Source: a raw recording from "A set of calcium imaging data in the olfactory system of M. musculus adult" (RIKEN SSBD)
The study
In vivo two-photon GCaMP imaging (Olympus FV1000) of the adult mouse olfactory system, covering sensory neuron cell bodies, their axon terminals in glomeruli, and mitral/tufted (M/T) cells. The collection compares activity during nasal airflow and during odors at several dilutions.

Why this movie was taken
It is trial 3 at airflow rate 100 (probably mL/min) in field posterior1, one of repeated trials at several rates (50, 100, 200 and 300 are listed). It films M/T cell dendrites in glomeruli of a living mouse; the GCaMP variant is not recorded. Both panels show the same 509 x 509 µm field, 1.99 µm per pixel. Left: gray fluorescence, fixed contrast. Right: dF/F against the mean of 0-9 s: black no change, red +30%, yellow +80%, white +150% or more, blue -25%, cyan -50%. There are 104 frames, 0.429 s apart, from 0.0 to 44.2 s, as a 3-frame running mean. Airflow times are not recorded; onset near 13 s is only inferred from other sampled trials, and its end is unknown. No motion or bleaching correction was made, so tissue shifts can mimic signal, and sniffs cannot be resolved.

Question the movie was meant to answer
Does calcium in M/T dendrites change around nasal airflow, and if so where, when and in which direction?

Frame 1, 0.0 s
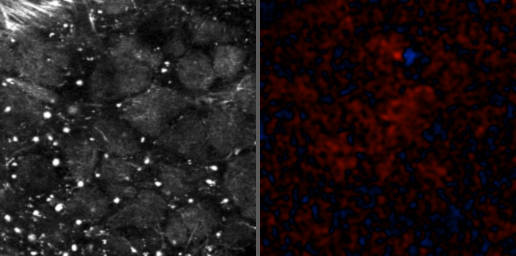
This is the glomerular layer of a living mouse's olfactory bulb, where mitral and tufted (M/T) cells extend apical dendrites into glomeruli and branch into dense tufts. The GCaMP-filled tufts form the rounded, faintly textured patches, roughly 60-120 µm across, separated by darker borders that probably hold juxtaglomerular cells and vessels. The scattered bright puncta and the fibers at one corner are not identifiable here; some may be autofluorescent material or meningeal collagen.

From other work, each glomerulus collects axons of sensory neurons expressing one odorant receptor. Their glutamate excites the tufts, while periglomerular and short-axon cells restrain both the axon terminals and the M/T cells. Sensory neurons are also mechanosensitive to a degree that varies with receptor type, and airflow alone excites many, but not all, glomeruli (reviewed in PMC13116878). Airflow may thus raise tuft calcium in some glomeruli, and recruited inhibition may lower it in others. The trial probes that balance.

At present the M/T cells are at rest, well before the inferred airflow onset. Calcium lies close to its baseline mean, with a weak elevation of about 5% in several neighboring central glomeruli, probably spontaneous or breathing-related activity, though slow drift or bleaching could also leave early frames slightly high. At one glomerular edge a compact decrease sits beside a small increase. The bright puncta next to it show no matching pair, so a local change in one or two small processes or cells is likelier than tissue displacement.

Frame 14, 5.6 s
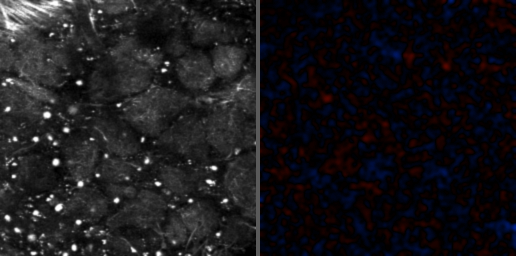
The M/T tufts stay near rest, with only small, unsynchronized fluctuations before the inferred airflow. The broad central elevation is gone by 0.9 s, and weak decreases spread through much of the field by 1.7-2.6 s. That drop is too quick for the slow drift suggested earlier, and repeat trials of this field mostly start without such an elevation, so a routine scan-start bleaching step is unlikely. It fits the end of a spontaneous or breathing-related calcium rise, though a focus shift remains possible.

Against that dip, a tuft on the left rises alone to about +7% at 2.1 s. One lower central glomerulus dips at 2.1-2.6 s, is slightly raised at 3.9-4.7 s, then returns to baseline. Confinement to single tufts suggests drifting spontaneous drive to the M/T cells sharing each glomerulus, but the changes are near noise.

At 3.9-4.7 s a thin branching process in a dark interglomerular gap brightens, leaving only a spot by 5.6 s. It may be a spontaneously active dendrite, though a fiber shifting through focus could look similar. The pair at the upper glomerular edge reverses: one spot inside the glomerulus fades and two neighbors brighten while the adjacent puncta hold still. That favors independently active small processes or cells there over tissue displacement.

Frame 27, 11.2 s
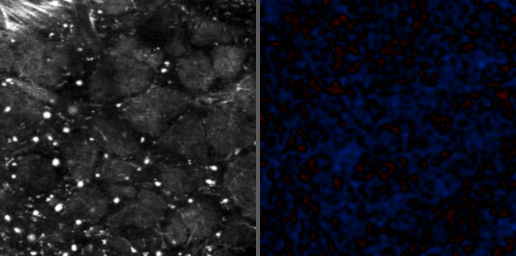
The M/T tufts show no sustained change as the inferred airflow onset nears, but neighboring glomeruli drift independently. The left-side tuft, faintly raised at 5.6 s, falls below its mean from 6.4 s, reaching about -5% at 7.7-8.2 s. The small lower central glomerulus beside it rises weakly from 7.3 s, to at most about +5%, and fades by 10.3 s. Because these changes roughly follow glomerular outlines and differ in timing, they probably reflect separate spontaneous input to each glomerulus's M/T cells, although they stay close to noise.

By 10.3-11.2 s a weak decrease, at most about 5%, covers much of the field, resembling the earlier dip at 1.7-2.6 s. Its spread argues against inhibition of a few chosen glomeruli. A shared fall in breathing-related or network drive is possible, as is a small focus shift; bleaching could add to it, since these frames fall after the reference period. If airflow does start near 13 s, the tufts would enter it already slightly below baseline, so a continuing decrease could not simply be credited to the stimulus.

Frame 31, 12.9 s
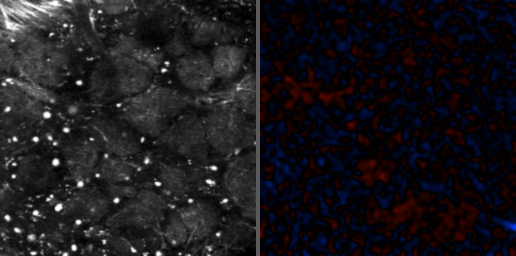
The M/T population is still at rest and recovers from its weak field-wide decrease, which persists at 11.6 s but has largely lifted by 12.4-12.9 s, so bleaching cannot explain most of it.

A few lower tufts end slightly above baseline. One lower glomerulus reaches about +5% and its neighbor +3% by 12.9 s, and a small lower central tuft about +5%. Each of these glomeruli or its neighbors drifted by as much earlier in the baseline, so this is not yet distinguishable from spontaneous or breath-related drive to single glomeruli. The onset of airflow cannot be read from it. If the rises are real, slightly stronger sensory-axon glutamate release onto those tufts would explain why they follow glomerular outlines.

A branching increase also appears along the fiber band and dark gap at the upper left, possibly active processes or tissue shifting through focus; a similar one came and went earlier. The narrow decrease along a process at the lower field edge reverses and returns through the baseline while puncta hold position, so a small focus change or that process's own calcium is likelier than lateral displacement or inhibition.

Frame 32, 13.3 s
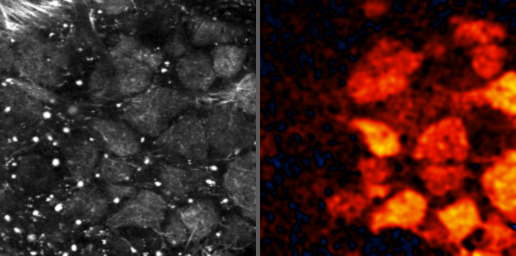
Many M/T tufts now fire together: calcium jumps from near baseline to between +20% and +60% in about a dozen glomeruli. The jump takes one frame step, and because three frames are averaged, the true step is probably larger and may fall slightly later. That matches the inferred airflow onset, and repeat trials of this field jump at the same moment, so a chance breath is unlikely. It suggests abrupt, shared sensory-axon drive, probably mechanical, perhaps amplified by glutamate spread among sister dendrites.

The response is selective. Active tufts fill sharply to their glomerular borders, while an adjoining tuft right of center, a round upper one and most of the left side stay near baseline. Different receptor inputs or local inhibition could explain this. Puncta hold their positions, so displacement cannot explain it.

The two lower glomeruli that stood a few percent above baseline just before are among the strongest, but so are the right-edge and spindle-shaped tufts, which showed no such rise. The small prelude therefore did not predict who responds. Several bright puncta remain unchanged beside active tufts, supporting autofluorescent material.

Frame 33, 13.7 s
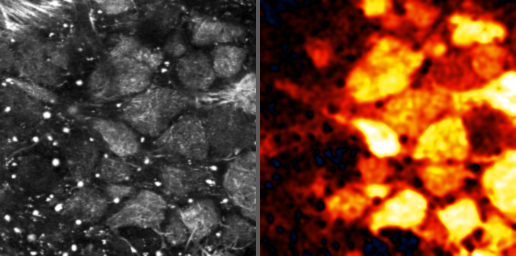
The M/T response is still building and is drawing in more glomeruli. The strongest tufts roughly double, several nearing or exceeding +150%, but averaging spreads one abrupt step over three frames, so doubling alone does not prove that drive is still growing.

Timing does differ between glomeruli. The large central tuft goes from barely raised to about +50%, and the upper right one more than doubles, while the round tuft just below it gains much less. Sensory axons of different receptor types probably differ in sensitivity or latency, with local inhibition adjusting the gain.

The round upper tuft counted as near baseline at 13.3 s now rises weakly, so it is late or weakly driven rather than silent, though out-of-focus neuropil may contribute. The tuft right of center remains close to baseline between strongly active neighbors, so neither general excitation nor scattered light explains the pattern. Most of the left side also stays quiet, with no clear sign of inhibition there.

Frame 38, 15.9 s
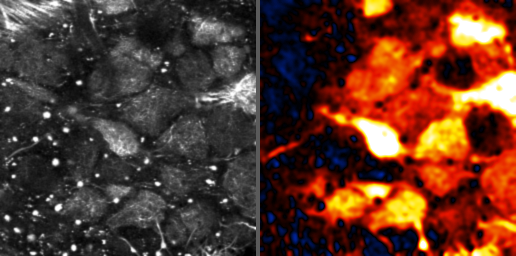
The M/T population peaks at about 14.2-14.6 s and then splits by glomerulus. The spindle-shaped central tuft and those at the upper right and right edge stay near or above +150%. The lower right tuft falls from about that level to a weak residue by 15.9 s, and the large central tufts and the big lower right-edge one also drop. Because one indicator reports both courses, its kinetics alone are unlikely to explain the split; probably sensory-axon drive adapts, or periglomerular inhibition grows, differently in each glomerulus.

The round upper tuft rises to about +30%, then returns to baseline by 15.9 s, so it was transiently driven. A small lower central tuft ends slightly below baseline. On the left, quiet glomeruli dip from 14.6 s while neighbors remain active, the first plausible sign of lateral inhibition, though weak and possibly focus-related.

Thin processes below a lower glomerulus and on the left brighten and persist, probably active dendrites, although a focus shift could reveal them too.

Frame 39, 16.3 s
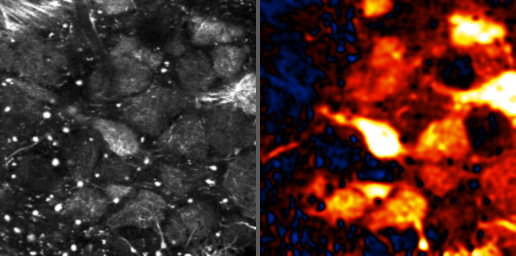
The M/T response is decaying across most active glomeruli, but at different rates. The large central tuft above the spindle-shaped one falls from about +27% to +10% in one frame step, and the upper central tuft fades from about +45% toward +30%. The strong tuft beside the spindle and the lower pair also lose calcium, but stay well raised, and the upper right tuft begins to slip. The spindle and right-edge tufts remain near +150%, where the display ceiling could hide a decline. Falling sensory-axon drive or growing presynaptic inhibition probably sets these different time courses, with indicator decay slowing all of them.

As the central tuft dims, a short curved process inside it stays brighter than its surroundings, so one dendritic branch may hold calcium longer than its neighbors.

The round upper tuft, transiently driven earlier, is back at baseline, with only patches slightly below it. On the left, weak decreases of about 5-8% spread a little, strongest along a fiber band. They could reflect inhibition outlasting excitation, but the tissue is also beginning to slide by a fraction of a micrometer, so a focus shift remains possible.

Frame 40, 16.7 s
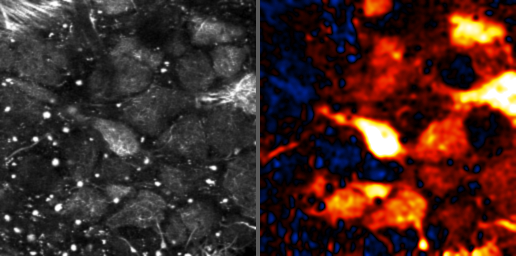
The M/T response keeps decaying, and the difference between adapting and sustained glomeruli widens. The tuft beside the spindle slips from about +57% to +40%, the upper central tuft drops to +30% or below, and the large central tuft is close to baseline. The spindle and right-edge tufts stay near +140%, the upper right tuft falls to about +110%, and the lower pair loses a smaller share of its calcium. Continued drive to some glomeruli, while input adapts or inhibition grows in others, remains the likeliest explanation.

The curved process in the central tuft now dims along with it, so the earlier idea that it holds calcium longer is weakened; it may simply be less diluted by surrounding unresponsive neuropil.

The two weakly driven tufts beside the right-edge response, which had peaked at about +20% and +30%, are back at baseline rather than clearly below it; their small dark patches average out to near zero. Tissue below the spindle does fall, to about -5%. Lateral inhibition or reduced sensory drive could explain that, but slight tissue movement has begun.

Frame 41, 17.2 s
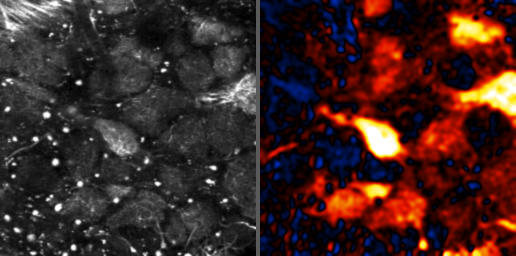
The M/T response is now declining even in glomeruli that had seemed sustained. The right-edge tuft drops below +150% over much of its area, to about +125%, so its fall is no longer hidden by the display ceiling, and the upper right tuft weakens too. The spindle's core stays at the ceiling, making it the most persistent. The tuft beside it slips from about +40% to under +30% in most places, and the lower pair now loses calcium faster. The glomeruli therefore probably differ in how fast drive adapts or inhibition builds, rather than falling into two fixed classes. Whether airflow is still on is unknown.

The large central tuft, excited earlier, has returned to baseline, with only small patches below it beside the spindle, so no undershoot is established there. The two weakly driven tufts by the right-edge response also average zero. The clearest decreases, about 3-6%, lie in the small tuft below the spindle and the tuft to its left. These are candidates for inhibition or lost background drive, but they are small enough for slight tissue movement to matter.

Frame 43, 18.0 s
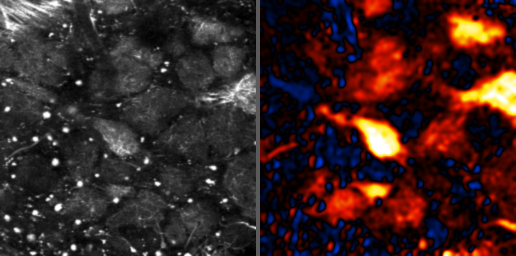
The M/T response no longer only decays: the lower part of the upper central glomerulus regains calcium while some others keep losing it. It climbs steadily from about +13% at 17.2 s to +20% at 18.0 s, while its upper part holds near +26%, so the whole tuft outline is now raised. Renewed sensory-axon input, perhaps in phase with breathing, or a release from inhibition could cause this; the change is small.

The spindle finally weakens, its above-ceiling core shrinking, and the lower pair declines. The small wedge-shaped tuft above the lower pair holds steady, as do the upper right and right-edge tufts, whose earlier fall has paused, and the tuft beside the spindle after a last small drop. Several glomeruli thus stop decaying together, which fits a partly shared modulation of drive laid over separate decay.

The small tuft below the spindle and the tuft to its left stay about 5-6% below baseline, while the large central tuft is at baseline. The remaining left dip follows a fiber, so displacement or a focus change may explain it.

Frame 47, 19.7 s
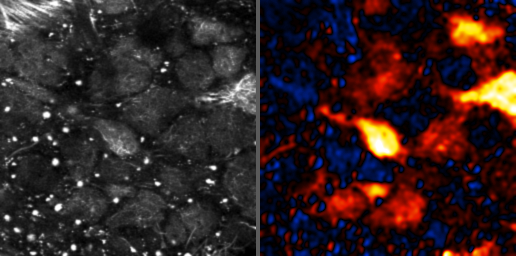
The rebound in the upper central glomerulus was brief. Its M/T tuft holds calcium at about +20-25% through 18.9 s, then fades at 19.3-19.7 s, as expected if a short rise in sensory-axon drive, perhaps from a breath, ended and the indicator decayed. The right-edge and upper right tufts also gain slightly until 18.4-18.9 s and then fall, the upper right one to about +70%, so that modulation is partly shared. Elsewhere the glomeruli diverge: the spindle's core and the small wedge-shaped tuft slowly lose calcium, the tuft beside the spindle nearly holds, and the right member of the lower pair regains some by 19.7 s. These opposite trends point to input or inhibition specific to each glomerulus.

The decreases now become clearer. Tissue below the spindle reaches about -8 to -10%, the tuft to its left -8%, and the round upper tuft's dip fills its outline at about -4%. The same tufts fall in repeat trials, so chance drift is unlikely. Outline-following decreases fit inhibition or a loss of sensory drive. However, the tissue has slid by nearly 1 µm and the left-side puncta dim by about 3%, so focus change or bleaching may contribute, and the large central tuft's loss is no larger than that slide predicts.

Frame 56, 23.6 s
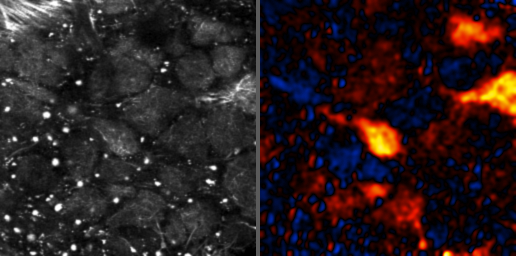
The M/T response moves from a fluctuating plateau to a shared decline. The plateau fluctuation is partly shared: the spindle, the right-edge tuft, the tuft beside the spindle and the wedge-shaped one sag together around 20.2-21.0 s and recover by 21.4-22.7 s. The upper right and upper central tufts run slightly ahead, the latter regaining about +20% at 21.0-21.5 s, while the right member of the lower pair dips when they rise. Repeat trials show a similar right-edge sag and recovery, so a common airflow- or breathing-locked modulation, reaching glomeruli at different phases, is likelier than independent wandering; sniffs themselves are not resolved.

From 23.2 s all these tufts lose calcium, and by 23.6 s the upper central tuft and the one beside the spindle are near baseline. The same fall begins at the same time in repeat trials, so the end of airflow, withdrawing sensory-axon drive, is more likely than a passing breath.

The large central tuft changes by only a few percent. The tuft below the spindle stays about 8% below baseline even as its neighbors fade, so inhibition driven directly by active neighbors is not clearly supported; lost drive or lingering inhibition fits as well.

A thin process below the right member of the lower pair brightens again by 23.6 s, as it does at about this time in repeat trials, so it is probably an active dendrite.

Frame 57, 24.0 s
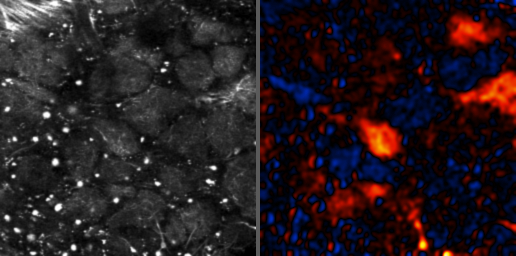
The M/T population is losing its excitation quickly, even in the most persistent glomeruli. In one frame step the spindle falls from about +70% to +46% and the right-edge tuft from about +64% to +34%, the upper right tuft weakens, and the tuft beside the spindle reaches baseline. This drop fits sensory-axon drive ending. Repeat trials of this field fall at the same time, so airflow stopping near 23 s is likelier than a pause between breaths; the remaining signal partly reflects slow calcium clearance and indicator decay.

The lower pair now separates: the right tuft breaks up into a weak residue, while the left one holds and the small wedge-shaped tuft loses only a little. The thin process below the right tuft brightens as that tuft fades while puncta stay still, so it is probably a dendrite with its own activity.

The large central tuft and the round upper tuft lie about 4-6% below baseline, and the decrease spreads into the round tuft's upper right neighbor, which had been excited to about +60%. Undershoot after excitation suggests lingering inhibition or lost background drive, though fading out-of-focus signal could unmask it.

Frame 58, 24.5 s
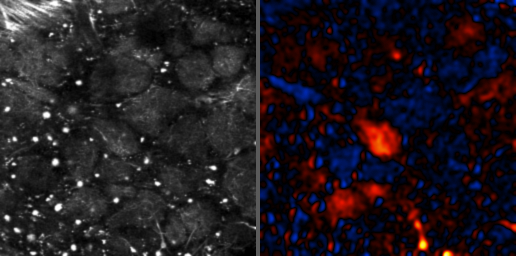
The M/T response is now ending at different speeds. The right-edge and upper right tufts lose well over half their remaining calcium in one frame step, falling from about +30% to +6-9%. The spindle only slips from about +46% to +35%, and the left tuft of the lower pair holds or gains a little. Since averaging can only soften such a drop, the indicator evidently can fall this fast. The spindle's persistence therefore probably reflects continuing sensory-axon drive or slower calcium clearance in its dendrites, rather than indicator decay alone.

The large central tuft's undershoot widens, the upper right neighbor of the round tuft dips further, to about -7%, and the tuft beside the spindle begins to dip weakly. All three had been excited during the response. The tuft just below the right-edge response, which was barely driven, stays at baseline, and the round upper tuft's dip becomes patchier. Decreases that appear in formerly active tufts as they fade fit lost background drive, lingering inhibition or fading out-of-focus signal better than inhibition freshly driven by neighbors.

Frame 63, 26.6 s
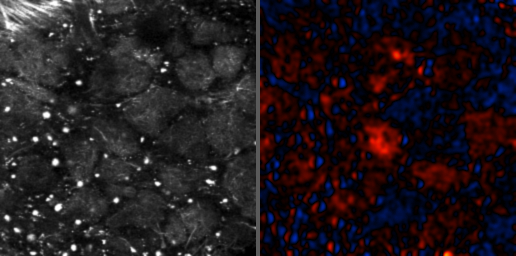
The M/T population is moving from shared excitation into a mixed aftermath. The spindle loses calcium gradually, from about +35% toward +22%, and the left member of the lower pair and the wedge-shaped tuft fade to weak residues. The right member passes below baseline from 25.3 s and stays there at about -5%, an undershoot that fits lingering inhibition or lost background drive.

Meanwhile, the right-edge tuft just below the earlier response, barely driven before, rises from 25.3 s to about +7%, and a smaller one below and right of the spindle follows from about 25.7 s to about +9%. Both fill their glomerular outlines. The dips beside and below the spindle lift, and the round upper tuft turns weakly positive. The right-edge tuft's late rise recurs in repeat trials, so release from inhibition or another airflow-offset effect is likelier there than a chance breath.

A small spot and a short process inside the upper central tuft also brighten from 24.5-24.9 s, probably single dendrites or cells. The thin process below the lower pair fades by about 26 s. Because the puncta did not move as it brightened and it brightens at the same time in repeat trials, an active dendrite remains likelier than a reversing focus shift. The left-side dip along a fiber largely clears, which a small focus change could explain.

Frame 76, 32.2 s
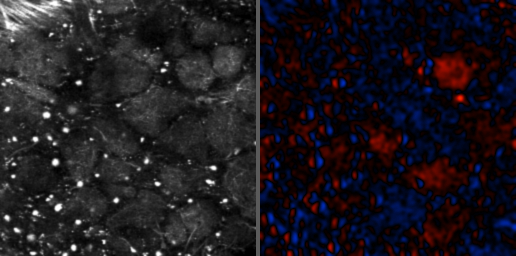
The M/T population has settled into weak glomerular fluctuations instead of a shared response. The spindle's calcium drops almost to baseline by 27.5 s, partly recovers to about +12% at 28.3 s, and then wavers at a low level. The round upper tuft, previously only briefly driven, rises to about +16% at 29.2 s, weakens, and rises again to +13% by 31.7-32.2 s. The tuft left of the spindle is raised to about +11% at 29.2 and 31.3 s with a sag between, one at the upper left is highest around 30.0-31.3 s, and one below and right of the spindle stays near +5-9%. The late right-edge rise fades.

These staggered times suggest separate spontaneous or breath-related input to each glomerulus. The round tuft is different: it climbs after the response in every repeat trial examined, so its rise is probably a rebound or offset effect. The dips in the large central tuft and the lower pair's right member persist, so lingering inhibition or slow baseline loss remains possible.

A compact spot below the round tuft appears by 28.8 s, nears +90% at its brightest around 30-31 s and decays. It lights up at the same place, up to about two seconds later, in repeat trials, so a fixed cell or dendrite, perhaps an external tufted cell, is likelier than a particle drifting into focus.

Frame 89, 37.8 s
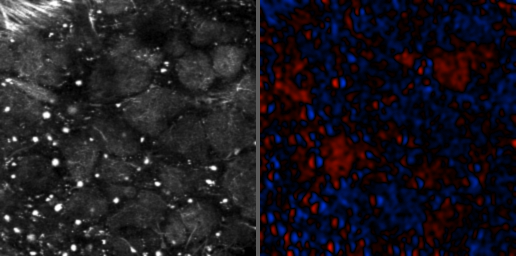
M/T activity remains local and weak. The round upper tuft stays raised, between about +6% and +14%, and is more persistent than most. The spindle reaches baseline at 33.9 s, returns to only about +5% at 36.9 s and fades again. The tuft left of the spindle, which stayed quiet during the main response, keeps waxing and waning: its earlier rise sags to about +3% by 33.0 s, fills the outline again at about +10% at 35.2 s, sags at 36.0 s and recovers by 36.9-37.8 s. With no shared timing, these changes probably reflect spontaneous or breath-related input, perhaps unmasked by reduced inhibition, rather than a continuing airflow response.

The upper left rise at 35.2-36.9 s is less certain: it is strongest along a fiber band while the corner fibers dim, so a tissue shift likely contributes. The broad lower central decrease deepens to about -8% at 33.0-33.9 s, largely lifts by 36.0 s and partly returns. Bleaching alone cannot reverse this way; fluctuating inhibition, background drive or focus could. The compact spot has nearly gone by 33.0 s, a course of a few seconds that fits a cellular calcium transient.

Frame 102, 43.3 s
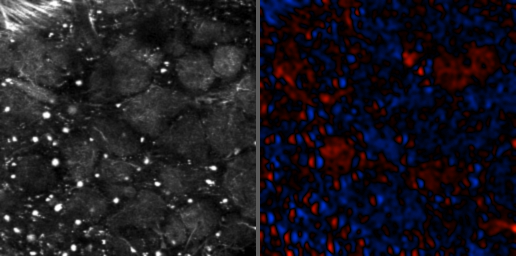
M/T activity stays asynchronous as the trial nears its end, with each glomerulus following its own course. The tuft left of the spindle dims to about +2% by 38.6 s, stays weak through 40.3 s and is raised again, to about +12%, from 41.2 s. The spindle itself is quiet and drifts slightly below baseline; the tuft below and right of it climbs to about +10% at 39.9-40.8 s and fades by 42.5 s. The round upper tuft is strongest around 38.6-40.3 s, at about +10-13%, then weakens as its upper right neighbor rises, reaching a similar low level by 43.3 s. Fluctuating spontaneous or breath-related sensory-axon input probably drives most of these changes; none suggests renewed shared airflow drive.

The rise along the left fiber band peaks at 39.5-40.3 s, and a process at the lower right edge flips from decrease to increase. Puncta throughout carry paired increases and decreases in the same orientation, as expected from a standing displacement of about 1 µm, so tissue movement explains these pairs better than calcium. The decrease beside the left-side glomerulus was already present at 38.6-39.5 s, while that tuft was weak, so it gives little support to inhibition driven by it.

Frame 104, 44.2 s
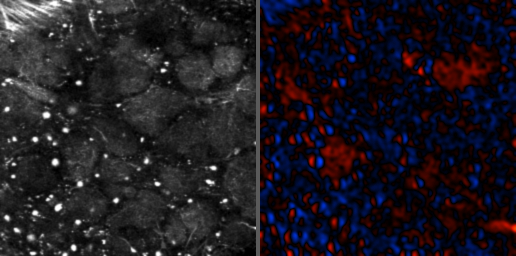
The M/T population ends the trial in weak, glomerulus-specific activity, with no return of the shared response. The tuft left of the spindle and the round upper tuft stay raised at about +10%, the latter's upper right neighbor at about +5%, while a patchy rise in a lower glomerulus right of center shrinks. Continuing spontaneous or breath-related input to each glomerulus could maintain this; in the round tuft, which also stays raised after the response in repeat trials, a lasting after-effect of airflow is a further possibility.

The lower central decrease thins by 43.8 s and turns patchy and partly positive by 44.2 s, including around the lower pair. Permanent bleaching cannot explain this recovery; returning background drive, easing inhibition or a focus change could. Puncta keep the same paired increases and decreases, so the tissue remains about 1 µm from its baseline position, and the weakest changes stay uncertain.

Overall, the trial shows an abrupt, selective calcium rise near the inferred airflow onset, decaying differently between glomeruli and mostly ending around 23-27 s. Decreases are weaker and less certain, so inhibition remains plausible but unproven.

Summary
Olfactory sensory axons excite M/T dendritic tufts within glomeruli, while local interneurons restrain both partners. GCaMP reports the resulting calcium balance. Until 12.9 s the tufts stayed near baseline, with fluctuations of a few percent. At 13.3 s about a dozen glomeruli rose abruptly, near the inferred airflow onset, and the response peaked around 14.2-14.6 s, above +150% in the strongest. Neighboring tufts ranged from strongly active to barely driven, which suggests different receptor inputs or local inhibition.

The decay was also glomerulus-specific: some tufts lost most of their calcium by 16-18 s, while the spindle-shaped, upper right and right-edge tufts stayed high until about 23 s, with a partly shared slow modulation. Most excitation ended between 23 and 27 s, probably at airflow offset. Decreases of about 4-10% developed in some weakly driven tufts and some that had responded. From about 25 s to the end, small, staggered rises of about 5-16% replaced the shared response; some were probably spontaneous, but that of the round upper tuft recurs in repeat trials.

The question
The movie answers it largely for increases. M/T calcium clearly rises near the inferred airflow onset: near baseline at 12.9 s, it jumps at 13.3 s and fills many glomerular outlines by 13.7 s, mainly in the center, right and lower field. By 18.0 s only some remain strong, and by 24.5 s mainly the spindle does. Displacement cannot explain rises this large while puncta hold position. Three repeat trials at the same rate show nearly the same map, onset and fall near 23-24 s, which ties the response to the stimulus schedule rather than to chance breaths.

Decreases are less certain. The clearest, below the spindle and in the round upper tuft, recur in the repeats, and the measured sideways shift is too small to cause them. But the tissue also slides by nearly 1 µm between about 14 and 18 s in every trial and left-side puncta dim by about 3%, so focus change, fading out-of-focus signal and bleaching remain possible. Without recorded airflow times, breathing or a no-airflow control, neither change can be assigned with certainty to airflow itself.

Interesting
1. The small tuft just below the spindle peaks near +50% at 14.2 s, falls to about -8% by 19.7 s while the spindle is active, and returns to baseline by 25.3 s. It dips in all three repeats as well (about -6 to -13%). Lateral inhibition could do this, but in other work suppressed M/T calcium nearly always came with suppressed glutamate input (PMC8059884), so reduced sensory drive is a strong rival. Test: image glutamate and calcium on the same tufts with motion correction and a reference dye.

2. The large lower right-edge tuft nears +150% at 14.2 s but is at about +12% by 18.0 s, while the spindle persists near +140%. The difference is clear; its cause, receptor-specific adaptation or presynaptic inhibition, is a guess. Test: image axon terminals and M/T tufts together, with and without GABA-B block.

3. The tuft just below the right-edge response never exceeds about +20% between strongly active neighbors, in this trial and its repeats, yet rises to about +7% after the response ends. It may receive airflow-insensitive axons, or inhibition that lifts at offset; some of its early signal may be out-of-focus light. The contrast is convincing; the mechanism is open. Test: vary flow rate, map its odor responses and image its axon input.

